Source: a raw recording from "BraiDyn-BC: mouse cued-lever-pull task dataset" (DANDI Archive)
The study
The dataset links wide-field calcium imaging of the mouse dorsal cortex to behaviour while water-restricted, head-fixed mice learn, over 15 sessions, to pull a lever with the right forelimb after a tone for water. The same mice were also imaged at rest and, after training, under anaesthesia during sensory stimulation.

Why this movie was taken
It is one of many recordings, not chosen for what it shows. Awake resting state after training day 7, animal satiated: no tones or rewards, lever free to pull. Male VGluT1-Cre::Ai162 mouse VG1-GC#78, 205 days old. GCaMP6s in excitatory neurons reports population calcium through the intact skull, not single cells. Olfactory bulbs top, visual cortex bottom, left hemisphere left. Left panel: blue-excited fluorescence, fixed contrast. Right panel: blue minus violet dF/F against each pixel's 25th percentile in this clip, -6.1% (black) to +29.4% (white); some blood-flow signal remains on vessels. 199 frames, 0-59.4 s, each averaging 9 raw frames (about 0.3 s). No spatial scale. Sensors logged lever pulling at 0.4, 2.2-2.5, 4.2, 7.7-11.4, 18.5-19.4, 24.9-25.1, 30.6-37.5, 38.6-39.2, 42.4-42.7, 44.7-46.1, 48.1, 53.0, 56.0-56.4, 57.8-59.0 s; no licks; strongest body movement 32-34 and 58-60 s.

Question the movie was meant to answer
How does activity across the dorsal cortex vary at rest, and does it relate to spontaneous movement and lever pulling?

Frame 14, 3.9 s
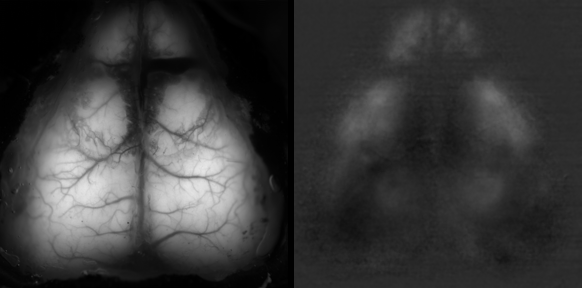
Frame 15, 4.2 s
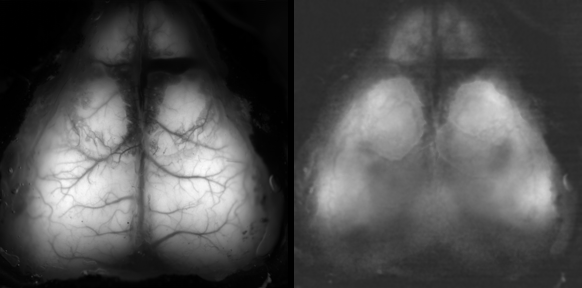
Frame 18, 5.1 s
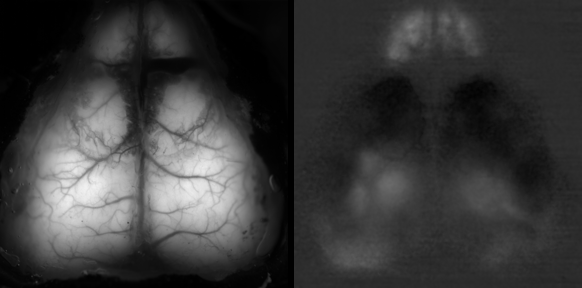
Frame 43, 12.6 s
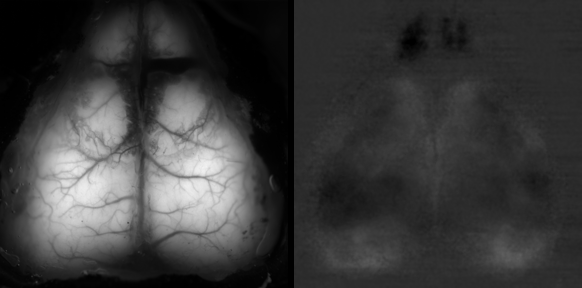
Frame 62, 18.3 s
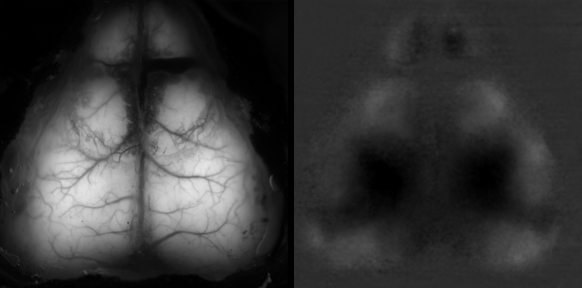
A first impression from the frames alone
Surge-type and parietal-type pulls occur in runs, as if a slow brain state selects the cortical pattern that accompanies a pull. Using the onset classes in the notes, the 13 classified pulls follow the order parietal (2.2 s), four surge (4.2-24.9 s), three parietal (30.6-42.4 s), three surge (44.7-53.0 s), two parietal (56.0-57.8 s). That is 5 runs, against about 7.5 expected from random order. Pull duration does not obviously separate the classes, since each contains brief pulls and a long one. Inference: posture or arousal may set whether lever movement comes with a face/motor burst or with limb feedback. Some 'pulls' may also be passive lever displacement during body adjustment. Thirteen events are too few to be decisive.

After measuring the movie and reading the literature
Two pull patterns, no proof of slow switching
When this one resting mouse moved its lever, its cortex showed either a brief front-and-side flash (7 of 13 pulls) or a rise in a mid-back patch, but the order of the two looks like chance and other recordings show many in-between cases.

First, what came out against the finding. The order of pull types in this clip, 5 runs in 13 pulls against 7.46 expected, gives p=0.12, and a graded index has no lag-1 correlation. None of 4 other movies with both types has significant runs. The tests that would settle it, on full rest sessions with pupil, limb video and lever force, could not be run.

What is seen: 7 of 13 pulls start with a frontal and lateral somatosensory rise of 9.7-19.3%, and 6 with at most 4.8% there. In 4 of those 6 the medial parietal patch rises clearly at onset; at 38.6 s it is late, and 57.8 s falls inside activity begun at 56 s. No circular shift of pull times matches the mean rises. Image shifts are at most 0.14 pixel and the frontal/lateral split stands in uncorrected blue fluorescence, so motion or subtraction did not make the maps.

Whether these are two classes is open. The gap is not significant for 13 values, and elsewhere 20 of 52 pulls fall inside it; only 3 of 52 are surge-type and 18 are mixed. The two-pattern description is therefore limited to this mouse and minute.

The runs are fragile. Dropping 57.8 s gives p=0.20, counting the 37.2 s surge gives 7 runs against 7.15, and only treating the omitted 0.4 s pull as parietal lowers p, to 0.08. Averaging to 0.3 s matters little: one later frame flips one label. Calcium decay would favour false runs, and a one-minute excerpt can show five runs by luck.

A slow state should also appear between pulls. The parietal-minus-surge signal decorrelates within 4-5 s, and pre-pull activity does not distinguish the types beyond chance. Evidence the other way is slight: GC#66 has lag-1 0.33, uncorrected p=0.045, and the late surges share a quiet stretch. Power was only about 31% for a sticky state, so the idea is unsupported, not disproved.

My explanation, inferred, is that different movements displace the lever: limb or body adjustment versus a brief twitch-like or face/forelimb movement. Parietal level follows the load sensor (rho 0.77), frontal does not, but lateral, olfactory, visual and retrosplenial signals follow it too, and load does not separate the pulls. Cause is untested.

The nearest paper opened, PMC9671502, already links pre-pull cortical state to self-initiated pulls; PMC11136495 ties different spontaneous behaviours to different ensembles. The source text read reports pull frequency at rest. Nothing new is demonstrated here.

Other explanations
1. Slow arousal or posture state selects the pattern: about 8%. For: 5 runs rather than 7.5; GC#66 lag-1; the 44.7-53.0 s surges lie in a stretch of low load and low olfactory-bulb signal. Against: runs, lag-1, between-pull and pre-pull tests. Low power: a 0.8 stay probability would be detected about 31% of the time, so not excluded.
2. A continuum, or one surge-then-parietal sequence in varying proportions, rather than two classes: about 40%, compatible with the best explanation. For: gap not significant, 18 of 52 mixed pulls elsewhere, parietal rise after surges. Against: no intermediate dS among the 13 pulls here.
3. Pulls sharing one movement bout inflate runs: shown for 56.0 and 57.8 s.
4. Artefact makes the two maps: under 5%.
5. Processing: 0.3 s averaging can move an onset by a frame (one label flips) and GCaMP6s decay carries activity into the next baseline, which would favour false runs; a 60 s excerpt of a 10-minute session can show 5 runs by luck.

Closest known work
Nearest opened: PMC9671502 (passages). Same: wide-field imaging of self-initiated lever pulls and spontaneous limb movements in mice, asking about activity seconds before pulls. It reports increasingly stereotyped pre-pull activity and pulls at particular slow-oscillation phases, and that repeated pulls affect the pre-pull signal. Different: rewarded pulls; no two map types or order test in the passages read.
PMC11136495 (passages): twitch, whisk, walk and pupil-oscillate epochs align with different cortical ensembles; no lever.
PMC12871110 (passages): 17 wide-field motifs and spontaneous forepaw movements; a genotype comparison.
PMC13738511 (abstract only): a rotational mode at rest predicts whether a cued pull follows.
PMC13326863 (not opened; abstract opening): whisking with whole-body twitches; a lead only.
Left as new: nothing demonstrated; the order test itself was not found in what I read and came out negative.

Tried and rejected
Seven label sets, lag-1 index, 15 window choices, one-frame onset shifts, gap test, strength cut, pre-pull comparison, signal autocorrelation, interval comparison, load and duration, circular shift, registration, blue-only signal, five other movies. Corrected from my first draft: discreteness of the classes is not established; the shorter gaps before switches are not significant; lateral cortex also follows load; 57.8 s flips in blue-only; the day-9 event at 24.9 s is not a surge (both signals fall). Could not be run: hidden-Markov fit on full sessions; relation to pupil, limb video and lever force.

